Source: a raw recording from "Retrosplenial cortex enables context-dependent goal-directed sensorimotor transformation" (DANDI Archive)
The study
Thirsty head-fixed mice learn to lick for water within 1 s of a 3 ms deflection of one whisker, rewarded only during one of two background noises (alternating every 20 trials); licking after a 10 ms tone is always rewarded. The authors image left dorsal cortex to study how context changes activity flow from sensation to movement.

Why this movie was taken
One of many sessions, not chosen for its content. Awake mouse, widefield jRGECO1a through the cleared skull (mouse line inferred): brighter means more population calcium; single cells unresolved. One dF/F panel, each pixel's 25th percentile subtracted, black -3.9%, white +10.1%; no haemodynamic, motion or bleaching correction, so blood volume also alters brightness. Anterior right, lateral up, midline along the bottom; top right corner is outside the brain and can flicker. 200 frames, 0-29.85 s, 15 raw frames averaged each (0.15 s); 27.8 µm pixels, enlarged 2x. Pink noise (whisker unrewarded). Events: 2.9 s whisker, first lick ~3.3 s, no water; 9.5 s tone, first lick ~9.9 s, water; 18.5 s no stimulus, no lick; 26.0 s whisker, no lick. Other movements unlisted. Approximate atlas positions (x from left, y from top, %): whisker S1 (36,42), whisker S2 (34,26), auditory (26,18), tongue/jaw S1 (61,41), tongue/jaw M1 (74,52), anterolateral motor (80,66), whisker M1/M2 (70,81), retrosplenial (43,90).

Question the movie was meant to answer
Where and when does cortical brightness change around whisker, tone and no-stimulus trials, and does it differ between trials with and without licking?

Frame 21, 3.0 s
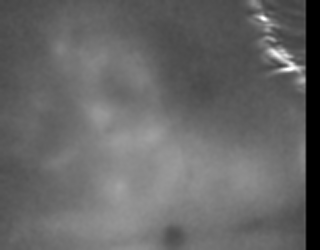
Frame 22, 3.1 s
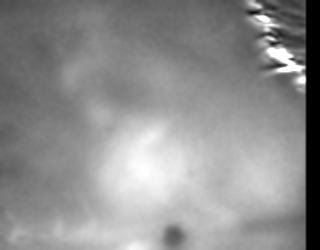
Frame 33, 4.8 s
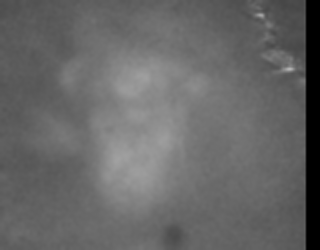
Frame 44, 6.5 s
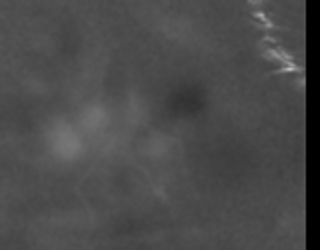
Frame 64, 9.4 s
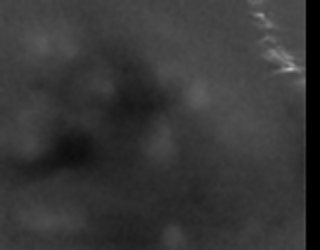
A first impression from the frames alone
One S1 patch acts as a flip-flop node: often the hottest spot, at other times an isolated local pause. In the frames, nearly the same patch carries the compact bursts at 7.7, 19.5, 21.6, 23.9, 25.5, 26.4 and 28.9 s, and is the centre of rounded isolated lows at 8.4, 15.8, 18.8 and 24.3 s while neighbouring orofacial or visual cortex is at baseline or active. At 21.5 s it is the only clearly lit S1 spot inside the broad low. Inference: a locally excitable territory, perhaps nose, lip or anterior whisker representation, may start bursts and also enter pauses alone, through local synaptic depression or inhibition from active neighbours. The notes describe these events one by one, not as one recurring node.

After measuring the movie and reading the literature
One face-touch cortex patch fluctuates more than neighbours
In five calcium clips from four awake mice, one small spot in the face-touch cortex, just in front of the whisker area, repeatedly brightens or dims relative to its surroundings; the tests found no clear two-state switch, and why it fluctuates was not tested.

Three tests the idea needs could not be run: a touch map to name the territory, face video to separate inner activity from movement, and spikes to show pauses or excitability. The two mechanisms the reader proposed also fared poorly.

What is seen is a compact patch of facial touch cortex with unusually large swings relative to its surroundings. In the main clip it is the field maximum, locally hottest in 36 and darkest in 32 of 200 frames against about six expected, in 24 bright and 19 dark runs. Bright and dark extremes share nearly the same pixels. At 21.5 s it is the lit S1 spot in a broad low, and reaches +8.4% one frame later.

The same position ranks at the 97th-100th percentile in 5 of 5 calcium clips from four mice and does not stand out in the single tdTomato clip. It survives other filters and removal of clipped or jumping frames, so those display effects did not create it. Fifteen-frame averaging cannot place a spot, but it blurs timing; these are 30-s excerpts, the second half of this one being stronger. Signal amplitude matters: after scaling each pixel, the excess stays in 4 of 5 clips and vanishes in PB175.

A switch is not established. Bimodality is below threshold in 5 of 5 clips, although a weakly separated switch would be missed. Named isolated lows are mild, at the 16th-33rd percentile of the spot's own range. Low patch with bright anterior cortex is rarer than chance in 5 of 5 clips; an earlier residual-based measure pointed the other way (36 of 82 lows, about 14 expected), but is biased by its subtraction. Depression after bursts exceeds its null in 1 of 5. The patch leads its surround in 3 of 5 clips, and foretells cortex-wide rises in 1 of 5.

I favour graded activity of an anterior whisker, nose or lip territory, following neighbouring S1 (r 0.87-0.91). The name is inferred from position; cause is untested. Whisking or sniffing may drive it, and a misregistered C2 response is not excluded.

The nearest paper opened, PMC8055070, already places preferred wave sources in S1 under anaesthesia. What is left is a repeatable site in four awake task mice. I found no report of it in the source-paper passages read. Whole-session maps with face video and untrimmed mice are the decisive tests.

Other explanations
Probabilities may overlap.
1. Two-state flip-flop, 7%. Bimodality coefficient 0.44-0.47 in 5 of 5 calcium movies, under 0.555; simulated switches give 0.41, 0.50 and 0.59 at 2, 3 and 4 SD, so a weakly separated switch is not excluded. For it: two Gaussians beat one clearly in the main movie (BIC gain 34) and modestly in two others (8.0, 8.6), which skew alone can also give.
2. Lows caused by inhibition from active anterior cortex, 5% as main cause. Low patch with high anterior strip: 3, 4, 2, 4, 2 frames against about 10-11 expected, below the 5% null in 5 of 5 movies. For it: residual-defined lows coincide with anterior activity in 36 of 82 frames vs about 14 expected, but the ring subtraction favours that result. A local subtractive effect on top of shared drive remains possible; examples f110, f163, f166.
3. Depression after bursts, 5%. r -0.11, -0.17, -0.18, +0.08, +0.03; beyond the null in 1 of 5.
4. Burst-initiating node, 15%. Leads ring at the 99th percentile of sites in 3 of 5 movies, 59th and 70th in the rest. Prediction of the next cortex-wide rise beats the null near the patch in 1 of 5.
5. Unrecorded whisker, nose or lip movement drives it, 40%; not testable here, compatible with the best explanation.
6. Regional signal amplitude (indicator, optics, baseline F0) explains the excess, 15%. It can explain PB175 and part of the other counts, not the isolated timing.
7. Blood, motion or illumination, under 5%: one tdTomato clip negative.
8. C2 whisker response misregistered, 10%: several whisker trials include or border the patch, including f20 in the main clip, though most bursts are not at whisker times.

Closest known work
Nearest: PMC8055070 (opened, passages): in anaesthetised mice, voltage-wave sources, sinks and saddles have preferred places, sources mainly in primary somatosensory cortex. Same: S1 as a preferred place of local spontaneous events. Differs: anaesthesia, voltage, delta waves. Left as new: the reproducible site anterolateral of the whisker point in four awake task mice, with bright and dark relative events.
PMC7026117 (opened, passages): spontaneous limb and barrel motifs, stress dependent; no isolated lows reported in the passages read.
PMC5328594 (opened, passages): spontaneous motifs in awake and anaesthetised mice, nose and mouth S1 parcels; spike-triggered maps, not local variance.
PMC9722264 (opened, passages): slow-wave vs persistent states, noting local slow waves; no fixed node in passages read.
PMC9974100 (opened, passages): upper-lip/jaw S1 activity and synchrony in a facial-pain model; similar region, different cause.

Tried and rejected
- Residual-based competition test: excess of lows with anterior activity (36 of 82 vs about 14), set aside as biased by the ring; raw-signal test gave the opposite.
- Lead and prediction of global rises: inconsistent.
- Post-burst depression: no consistent effect.
- Pure amplitude account: weakened but did not remove the effect in 4 of 5; removed it in PB175.
- Single-trial whisker maps: too mixed with spontaneous activity to settle registration.
- First run of the local-contrast script crashed at printing, rerun as a check.

